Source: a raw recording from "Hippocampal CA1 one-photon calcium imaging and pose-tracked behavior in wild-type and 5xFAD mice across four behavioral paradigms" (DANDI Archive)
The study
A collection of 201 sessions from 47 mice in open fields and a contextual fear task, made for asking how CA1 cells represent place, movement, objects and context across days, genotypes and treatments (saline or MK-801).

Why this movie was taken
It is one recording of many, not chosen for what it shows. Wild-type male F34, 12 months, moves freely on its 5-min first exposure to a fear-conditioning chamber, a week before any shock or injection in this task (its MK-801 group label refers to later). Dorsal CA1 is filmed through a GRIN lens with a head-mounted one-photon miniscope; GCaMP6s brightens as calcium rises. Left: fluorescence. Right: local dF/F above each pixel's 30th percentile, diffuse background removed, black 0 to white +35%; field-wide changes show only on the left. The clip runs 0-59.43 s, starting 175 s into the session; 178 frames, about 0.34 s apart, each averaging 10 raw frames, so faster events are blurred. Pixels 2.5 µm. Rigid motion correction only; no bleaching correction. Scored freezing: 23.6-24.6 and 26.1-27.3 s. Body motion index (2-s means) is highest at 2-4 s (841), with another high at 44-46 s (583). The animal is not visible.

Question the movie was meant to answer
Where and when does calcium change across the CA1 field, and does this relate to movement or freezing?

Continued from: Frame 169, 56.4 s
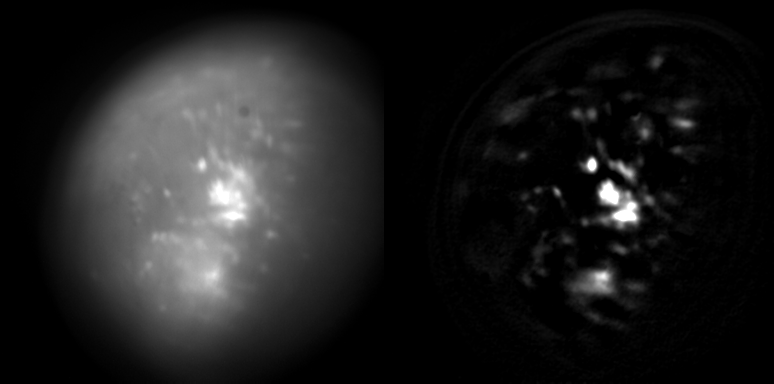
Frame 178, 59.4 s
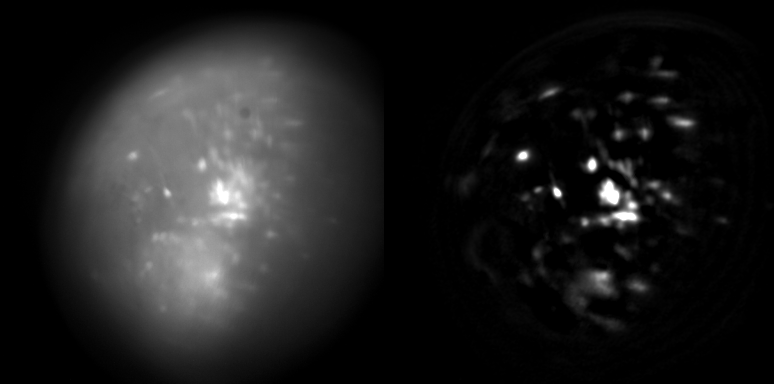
CA1 ends the clip by reactivating two cells strongly on the far side of the field while the local group keeps firing. The more distant one lies at the site of the small isolated cell of 51 and 54 s: it is faint at 56.4 s, clear by 57.1 s and intense by 57.8 s, then holds. Nearer the column, a cell brightens sharply between 57.8 and 58.4 s at the same place and with the same shape as the one that burst by 47.7 s, so it is almost certainly that cell. Thin processes at both ends light up with its soma, probably dendrites carrying calcium during a strong burst. Both cells also brighten in the raw fluorescence.

The merged signal and lower compact cell remain intense. The thin band beside them resolves into separate foci by 59.1 s, favouring a row of neurons over the dendrite suggested earlier. Two sources across the column brighten from 59.1 s.

Near the dark speck, two compact foci brighten in turn, one near 57.4 s and the other by 58.1 s, at sites of cells active earlier. Their clear raw rises favour renewed firing, though the sharpening upper streaks allow some refocusing. No freezing is scored. Across the minute, cell onsets continued through movement highs and brief freezing without an obvious common response to either. The diffuse glow did rise from just before the late movement high and is still above its earlier level.

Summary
CA1 cells, probably mostly pyramidal cells, fire bursts in sparse, changing subsets. Calcium enters with each burst, and GCaMP6s reports it as a flash that fades over seconds (typical time constant about 4 s). Throughout this minute, small groups took over from one another. A central broken ring and paired lower sources were active first (0–9 s), then lower cells (10–21 s) and a side group (17–22 s). Central and side cells followed, the main central cell staying bright from about 30 s into the early 40s. An isolated cell flared near 30.5 s and again at 47.7 s, when its thin processes lit up with it. Many cells fired more than once. From 50 s neighbours beside the lower column joined within seconds, and by 53 s they formed an intense local group that lasted to the end. Behind the cells, the diffuse glow of the whole field sank about 11% from 16–19 s to its low near 33–35 s, then rose from about 44 s to its highest level at 51–54 s, about 15% above 42–44 s. Broad patches, streaks and part of this glow probably reflect focus or tissue shifts.

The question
Partly answered. Where and when is fairly clear for compact cells: onsets are scattered, with no more than borderline evidence of clustering beyond chance, and the most concentrated activity lies beside the lower column from 50.7 to 59.4 s. For single cells, no relation to behaviour appears: onset counts did not follow the movement index (rank correlation near 0), several cells rose together where movement was lowest (8.7 s), and cells rose around and during both freezing bouts (24.2 and 26.9 s) as well as without freezing (9.1, 17.1, 35.9 s). Field-wide, the 2–4 s movement high brought almost no change. The glow began rising shortly before the 46–48 s high, climbed steeply through it and outlasted it. In three other wild-type mice on the same first exposure the glow tended to be higher with movement (rank correlations 0.33–0.59), but here the link is weak (0.11). The glow also followed small slips of tissue against the optics (rank correlation −0.67), so calcium, blood flow and focus cannot be separated. This argues against a large shared cellular response, not against tuning in individual cells. Two short bouts, 2-s movement means, no position and averaged frames limit the test.

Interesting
1. The isolated cell of 30.5 s, the bursting cell of 47.7 s and the process-bearing cell of 58.4 s share one place and shape, to within about 2 µm. One cell almost certainly fired repeatedly, perhaps on returning to a place. I am confident of the identity, unsure of the cause. Test: extract its trace over the session and align it to position.

2. Processes brightened with that soma at 47.7 s, then lost a quarter to two fifths of their signal by 49.0 s while the soma lost about a tenth in the unsaturated raw image. This could be dendritic calcium during a strong burst, perhaps a plateau potential. Moderately sure; overlapping neurites or an interneuron are possible, since the CAG promoter does not restrict GCaMP6s to pyramidal cells. Test: use unaveraged frames, then two-photon imaging with cell-type labels.

3. The late local group overlaps the region of the opening ring (0.0, 59.4 s). Neighbours might share input, or this patch may simply be best focused. Low confidence, because saturation and shared haze also tie neighbours together. Test: demix the sources, then compare pairwise correlation with distance against time-shuffled traces.

